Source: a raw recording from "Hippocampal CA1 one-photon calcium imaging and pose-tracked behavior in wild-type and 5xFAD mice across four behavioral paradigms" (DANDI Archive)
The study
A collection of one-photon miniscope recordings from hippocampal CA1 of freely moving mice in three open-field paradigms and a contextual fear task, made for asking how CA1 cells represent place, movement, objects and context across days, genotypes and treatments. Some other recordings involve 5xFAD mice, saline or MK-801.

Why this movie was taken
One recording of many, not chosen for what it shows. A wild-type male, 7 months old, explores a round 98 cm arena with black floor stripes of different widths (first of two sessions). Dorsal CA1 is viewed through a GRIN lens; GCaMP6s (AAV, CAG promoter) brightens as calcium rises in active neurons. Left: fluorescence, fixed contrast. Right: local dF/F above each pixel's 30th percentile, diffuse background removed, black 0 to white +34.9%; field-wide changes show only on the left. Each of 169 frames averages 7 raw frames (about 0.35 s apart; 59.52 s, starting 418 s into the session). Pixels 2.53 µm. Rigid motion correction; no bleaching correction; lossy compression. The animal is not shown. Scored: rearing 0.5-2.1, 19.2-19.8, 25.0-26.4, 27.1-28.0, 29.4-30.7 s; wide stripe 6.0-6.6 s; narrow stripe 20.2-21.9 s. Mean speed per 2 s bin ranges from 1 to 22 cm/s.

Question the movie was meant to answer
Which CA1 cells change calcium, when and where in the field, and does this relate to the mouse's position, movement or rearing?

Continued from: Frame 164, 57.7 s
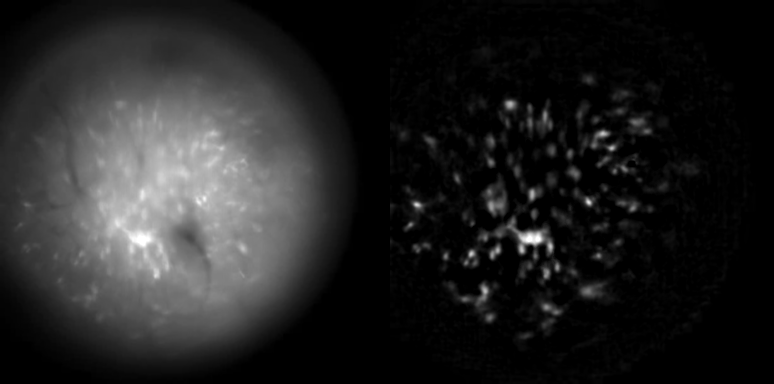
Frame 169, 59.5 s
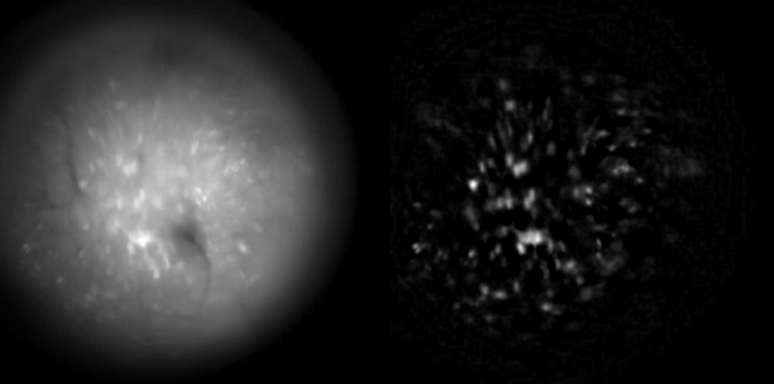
CA1 ends the recording by passing activity between close neighbours as the mouse speeds up to about 18 cm/s and clips the centre zone at 58.4–59.0 s. Up and left of centre, two adjoining sources are faint at 58.1 s. The upper surges by 58.5 s and then dims, as the lower overtakes it by 59.2 s and broadens into two lobes by 59.5 s. This staggered exchange fits bursts in at least two cells, though refocusing may add to the broadening. A compact cell to their lower left, near a vessel, is the clearest new burst: it appears at 58.5 s and climbs to 59.5 s without moving.

The bar beside the lower vessel dims slowly in place, as GCaMP6s decay after sustained firing would produce. Its forked line and the far-left star also weaken, while the loose patch left of centre resolves into a row of spots by 58.8 s, so it probably blurred several sources together. No rear or stripe crossing is scored. Fast movement through new places could drive the bursts, but one short run without the mouse's track cannot separate location from speed.

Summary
CA1 pyramidal cells fire bursts that admit calcium. GCaMP6s reports each as a quick rise and a decay over a second or more. Throughout, a changing subset of cells was active, with no single field-wide volley: at most about 8% of the compact sources began to brighten in one 0.35 s step (23.0 s). Under this, field-wide fluorescence waxed and waned by about a quarter, high at 23–30 s and lowest at 48–52 s. The most convincing bursts came from compact sources that stayed in place: the ribbon-end cell (14.2–19 s), the left pair and a third cell near it (22.3–24.4 s), the rounded central source (27.6–34 s), another left pair and a cell up and left of centre (45.0–54.2 s), the source beside the lower vessel (55.3–59.5 s), and a late cell near a vessel (58.5–59.5 s).

Groups of sources changed shape together at 20.2–20.9, 29.1–30.5 and 34.4–35.8 s. Tissue moving through focus could do this, but the lower vessel and a steadily bright spot lost no more than a few percent of their sharpness, so only small depth shifts remain possible and turnover of overlapping cells is at least as likely.

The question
Partly. Candidate cells changed calcium at the left of the field (22.7, 46.8 s), centre (31.9 s), up and left of centre (46.8 s) and beside the lower vessel (59.5 s), scattered among differently active neighbours.

Movement gives the clearest relation. The active pattern changed faster over two seconds when the mouse moved at 10 cm/s or more than at 4 cm/s or less (mean decorrelation 0.50 against 0.29), holding nearly steady at 14–18, 30–34 and 47–53 s. Field-wide fluorescence followed speed, best about two seconds later (rank correlation 0.76). This fits place cells changing with position, but speed, tissue motion and place are not separated. In four other recordings, one from this mouse, brightness followed speed clearly in two and pattern turnover clearly in none, so the turnover relation is provisional.

Rearing remains unproven as a cause: several cells rose before a rear (18.4, 24.4 s) or after one (31.2 s), and similar changes occurred without rearing. The cell up and left of centre rose before the narrow-stripe crossing. One crossing of each stripe cannot separate stripe from place or speed. Only speed and centre or wall zone are known, so place tuning remains a guess.

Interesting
1. Cells kept bursting while the mouse was almost still by the wall (14–18, 31–34, 45–54 s), sometimes re-firing within seconds. In other work CA1 cells encode location during immobility (PMC13400744); ripples could also contribute. I am fairly confident of the bursts, not of the cause. Record field potentials and test whether onsets follow ripples or whisking.

2. Neighbours often fired differently. Among about 180 sources, pairs 20–30 µm apart co-varied no more than distant ones; closer pairs did slightly, perhaps through shared light. A two-photon study likewise found nearest neighbours' place fields no more alike than distant ones (PMC12933062). Moderate confidence from one minute. Extract single-cell traces and compare tuning with distance.

3. Field-wide brightness rises after movement starts. It may be summed cell and neuropil calcium, blood flow or a shift toward the lens; in head-fixed mice, running increased hippocampal tissue motion (PMC5327464). Confidence in the relation is moderate and in the cause low. Record head acceleration with a calcium-insensitive fluorophore and vessel diameter, then test which predicts it.

